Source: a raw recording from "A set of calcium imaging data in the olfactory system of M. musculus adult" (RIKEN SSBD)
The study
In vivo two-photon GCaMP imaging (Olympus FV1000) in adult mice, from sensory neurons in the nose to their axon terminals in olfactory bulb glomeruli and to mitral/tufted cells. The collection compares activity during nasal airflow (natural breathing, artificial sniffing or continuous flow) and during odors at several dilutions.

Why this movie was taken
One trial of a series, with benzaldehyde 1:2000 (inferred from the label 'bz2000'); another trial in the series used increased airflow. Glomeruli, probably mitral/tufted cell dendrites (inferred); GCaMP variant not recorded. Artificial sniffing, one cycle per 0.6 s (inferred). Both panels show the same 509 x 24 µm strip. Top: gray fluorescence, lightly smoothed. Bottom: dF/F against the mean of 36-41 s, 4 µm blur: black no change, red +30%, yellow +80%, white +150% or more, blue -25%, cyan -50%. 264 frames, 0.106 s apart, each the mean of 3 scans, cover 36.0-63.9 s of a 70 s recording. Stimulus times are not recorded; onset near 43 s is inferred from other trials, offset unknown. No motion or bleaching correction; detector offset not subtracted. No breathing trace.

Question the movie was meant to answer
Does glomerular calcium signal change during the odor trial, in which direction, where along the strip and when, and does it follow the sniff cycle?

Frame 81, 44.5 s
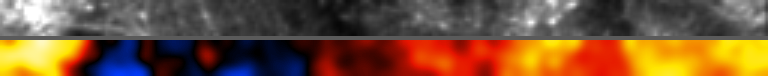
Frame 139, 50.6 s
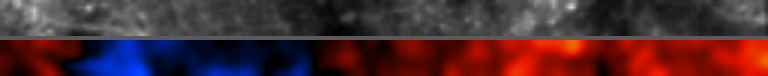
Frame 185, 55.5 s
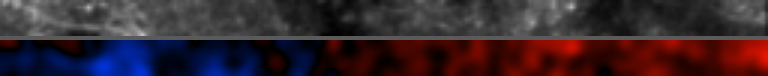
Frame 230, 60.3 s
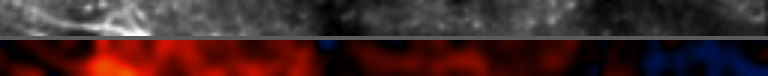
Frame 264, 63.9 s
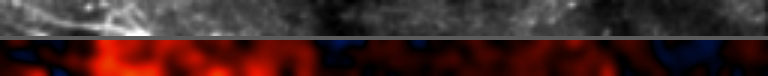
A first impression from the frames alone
After odor the silenced glomerulus bursts more strongly than at rest, and the gain builds over several sniffs. Seen: bursts return at 56.6 s and peak at about 3, 8, 11, 14, 19 and then 26% above baseline, with up to 45% at the strands. They stay at 16-30% to the end of the movie with a raised floor. The step-by-step growth and persistence for at least 4 s after levelling do not look like a single rebound spike. Inference: release from inhibition, receptor neurons regaining sensitivity to airflow after being held inactive, or intrinsic tuft excitability could all do this. A per-sniff build-up would be a short memory of the odor carried by a glomerulus that the odor did not excite.

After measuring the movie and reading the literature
A silenced smell relay rebounds after odor
In the one odor trial available, a patch of mouse olfactory bulb that stopped responding to each sniff during the odor came back with sniff responses about 1.7 times larger than before, building up over about five seconds and lasting to the end of the recording.

The missing tests come first. There is one odor trial, one glomerulus and no blank trial, so cause, site and repeatability are untested.

What is seen is clear. The bright-strand glomerulus fires a small calcium burst with every artificial sniff at rest. When its neighbours light up near 43 s, its bursts almost vanish and its fluorescence falls below baseline. When they switch off near 55.5 s, its bursts return within one or two sniffs and then grow past resting size. In the last 8 of 8 cycles, peak, amplitude and mean all exceed every one of 11 pre-odor cycles. Amplitude rises from 8.7 to 14.8% (x1.69, 95% 1.55-1.85) and the mean by 10%, with a time constant near 2.4 s.

The first reader's numbers hold, with two limits. Most early growth in peaks is the floor climbing out of suppression; burst size itself recovers at once and grows later. And sniff rate was fixed, so growth per sniff cannot be told from growth per second.

In the airflow trial of the same strip, the same window shows no change (x0.99). In-plane drift is below a tenth of a pixel. A simple brightness change fails: it would need a detector offset of 85% of the signal, and the two panels together allow at most about 38%. Three-scan averaging and a fixed baseline cannot create growing bursts. A shift in depth is not excluded.

Three measurements go against a rebound private to the silenced glomerulus. The mid region, which the odor excited, also gained modulation in 8 of 8 late cycles (x1.75). Mid2 gained x1.45. And pre-odor modulation was weaker than in the airflow trial, against which the gain is only x1.3. In favour, mid and mid2 stay below their airflow-trial rest while the glomerulus exceeds both references; its mean rise is larger and stops at its borders.

Rebound after odor-evoked inhibition is my best reading, at about 60%; a field-wide rise from a depressed baseline is the main rival. Rebound is a known kind of event: 4 of 7 odor-inhibited juxtaglomerular neurons overshot their prestimulus rate (PMC3578271), and tufted-cell rebound is taken as given elsewhere (PMC8127944). What remains new is its form: a larger response to each air pulse, building over several sniffs. I did not find that in the open papers read; the likely source paper could not be opened. Reduced glutamate input often accompanies suppression (PMC8059884), so receptor axons are a fair suspect. Repeat and blank trials, a longer tail, varied sniff rate and axon imaging would settle it.

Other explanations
1. Field-wide rise in airflow-driven activity or brain state after odor, from a baseline depressed by earlier trials. FOR: mid 8 of 8 cycles and mid2 also rise; pre-odor modulation is below the airflow trial in all regions. AGAINST: left x1.10 (0.71-1.61) and right x1.12 (0.99-1.27) do not reliably change; the largest mean rise is bounded by the glomerulus; only this glomerulus exceeds rest in both trials (14.8 against 8.7 and 11.3%). About 23% as main cause.

2. Trace odor left after offset, now weakly exciting this glomerulus. FOR: slow time course. AGAINST: the same odor silenced it; burst timing relative to the right region is little changed (85 to 92 degrees). About 7%.

3. Disinhibition from the strongly driven left neighbour, which falls to about -13% after odor. FOR: timing of the early phase. AGAINST: the neighbour is back near baseline by 60-61 s while the overshoot persists. A circuit version of rebound, counted in the main explanation; possible for the early part only.

4. Focus, drift, vessel or indicator effects. AGAINST: offset test, sub-pixel in-plane drift, border-bounded rise. A z shift that brings in more active dendrite cannot be excluded without a z-stack. About 5%.

5. Slow spontaneous fluctuation. AGAINST: baseline window means range from -0.8 to 1.1% against a 10% rise; none in the airflow trial. About 5%.

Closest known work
NEAREST: PMC3578271 (opened in part), juxtaglomerular neurons in the mouse bulb in vivo. Same: odor-inhibited neurons resumed firing after odor, and in 4 of 7 firing rebounded beyond the prestimulus level; OFF calcium responses also described. Differs: single juxtaglomerular cells and spike rates. Left as new: the overshoot in glomerular neuropil as a larger response to each air pulse, building with tau about 2.4 s; the passages read report no such build-up.

PMC8127944 (opened in part), mitral/tufted glomeruli and plumes. Same: states that inhibition induces excitatory rebound in tufted cells (citing Cavarretta 2018) and extends its window 1 s for it. Differs: assumed, not measured as a seconds-long gain.

PMC8059884 (opened in part), glutamate and calcium in mitral/tufted glomeruli. Same: suppressed responses, often with reduced glutamate input. Its references list mitral rebound discharge (Balu and Strowbridge 2007) and receptor-neuron inhibition (Inagaki 2020). Differs: no post-odor overshoot in the passages matched.

PMC3610170 (opened in part): apparent offset responses caused by sniff bursts in awake mice. Differs: burst rate here stays near 1.66 per s.

PMC13116878 (opened in part): airflow-driven basal glomerular activity and inhibited glomeruli; no rebound text found.

PMC7335155 (opened in part): antagonism in receptor neurons; no rebound found.

PMC4219419, PMC8275716, PMC5676773 (opened): no match for the rebound and offset terms. PMC4633092 not in the open collection.

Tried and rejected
- Drift, duplicate frames and clipping: rejected.
- Brightness scaling with an uncorrected detector offset: rejected; needs 85% offset, at most about 38% is possible.
- Change of burst phase after odor: none clear. The slow phase drift occurs in the control movie too. My earlier statement that phase was unchanged everywhere was too wide: relative to the right region the glomerulus moved 85 to 92 degrees, but the small, noisy mid and left signals moved 33 to 12 and 23 to 50.
- Projection, averaging or excerpting: each frame is the mean of 3 scans, giving about 5.7 frames per sniff. This can jitter single peaks (perhaps some of the 13-31% spread in strand amplitude) but sine fits give the same gain. The dF/F is a fixed 36-41 s mean, so it cannot create growing bursts; the strip is a single plane, not a projection. The excerpt hides 0-36 and 64-70 s, so earlier drift and the decay of the effect are unseen.
- Comparing absolute brightness between trials: set aside, display scaling differs.
- Exponential fits for the left and right regions: unstable, not used.

